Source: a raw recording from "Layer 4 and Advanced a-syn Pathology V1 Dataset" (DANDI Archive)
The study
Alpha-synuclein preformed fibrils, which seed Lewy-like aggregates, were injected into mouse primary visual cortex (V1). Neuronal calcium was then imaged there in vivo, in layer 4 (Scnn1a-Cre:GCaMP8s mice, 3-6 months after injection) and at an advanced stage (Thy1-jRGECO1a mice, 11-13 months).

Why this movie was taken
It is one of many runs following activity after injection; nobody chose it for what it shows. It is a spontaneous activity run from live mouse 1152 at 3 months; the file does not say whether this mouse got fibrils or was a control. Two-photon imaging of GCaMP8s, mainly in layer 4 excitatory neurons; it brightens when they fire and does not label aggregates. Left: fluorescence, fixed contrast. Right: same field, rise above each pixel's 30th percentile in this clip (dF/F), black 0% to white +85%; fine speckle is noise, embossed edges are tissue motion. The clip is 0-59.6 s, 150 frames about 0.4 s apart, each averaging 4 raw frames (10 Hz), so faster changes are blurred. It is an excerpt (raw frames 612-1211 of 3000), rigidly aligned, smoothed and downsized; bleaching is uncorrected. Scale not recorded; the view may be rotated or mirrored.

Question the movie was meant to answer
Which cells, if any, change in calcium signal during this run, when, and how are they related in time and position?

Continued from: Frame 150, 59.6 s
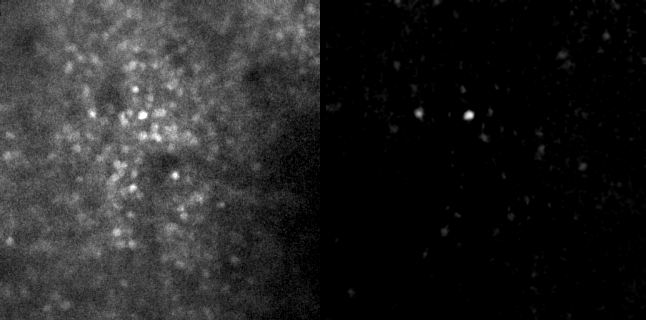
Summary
Layer 4 excitatory neurons exchange activity with one another and with thalamic input. GCaMP8s reports the calcium that enters when they spike. In this spontaneous run only a sparse, scattered fraction was strongly active at once, and the active set kept changing.

A bright central neuron and others rose at 0.4-1.6 s. Upper-central and lower neurons followed at 5-8 s, and an upper-flank group at 12-15 s. One lower lateral-edge neuron was strong from 15.2 s until it faded by 32 s. The set was largely replaced at about 31 s. From 37 s several neurons of the opening seconds returned, including the bright central one. Around 44-48 s two central neurons reached the display ceiling in succession. The lateral-edge neuron was strong again at about 50-55 s, and two neurons remained active at 59.6 s.

Many signals outlasted normal GCaMP8s decay, suggesting continued spiking. Weak field-wide lifts came and went, probably mixing neuropil activity, detected light and slight motion.

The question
The movie answers this partly. Many individual neurons clearly change: the isolated lower neuron at 0.0 s, 6.8-8.8 s and 31-35 s, the lateral-edge neuron at 15-31 s and again at 50-55 s, the bright central neuron at 1.6-7 s and 37-43 s, other central neurons at 44.4-49.6 s, and a central pair across the dark gap from 58.0 s.

Active cells were usually scattered, with only slightly more similar courses among near cells than far ones. Some neighbours rose together (12.4-14.8 s) or in turn (54.8-57.2 s), others diverged, and I saw no travelling wave. Near-joint onsets around 31, 38 and 58 s hint at shared input without proving it. The tissue moved at 4-10, 30.8-34.4 and after 54 s, around some of the largest turnovers, and the texture of quiet tissue changed as well. In running mice the imaged plane can shift by several micrometres (PMC7318612), so part of the turnover may be a change of plane; the strongest single-cell rises are too large for that alone. Behaviour is not shown. Sampling of 0.4 s blurs finer order and saturation hides peaks. Any effect of alpha-synuclein cannot be judged.

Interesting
1. The lower lateral-edge neuron stayed above half the display range for about 16 s, then returned to the ceiling near 51 s. This could be persistent firing or abnormal excitability. Four other spontaneous runs in the dataset each contain at least one cell with a comparably long signal, so it is not unusual here, though treatment is unknown throughout. I am confident of the duration, not the cause. Unsaturated traces over the full run, then targeted electrical recording, would test it; aggregate staining in treated and control mice would address pathology.

2. Part of the opening ensemble came back at 37-43 s: the strongest responder, the top-of-cluster neuron and a lateral neuron. The resemblance exceeds chance for independently time-shifted traces. An upper-central neuron, by contrast, was active near 7, 31-34 and 58 s with partly different partners. Cells may join partly recurring, flexible ensembles. Confidence is moderate, because the tissue also returned close to its opening position. Longer recordings with a depth reference and behaviour would test this.

3. One soma beside the lower dark gap stays bright in every frame but barely rises. It could express strongly, hold high resting calcium or fire almost constantly, which a 30th-percentile baseline would hide. I am confident of the brightness, unsure of its meaning. A calcium-independent reference label, lifetime imaging with a suitable sensor, or electrical recording could separate these.

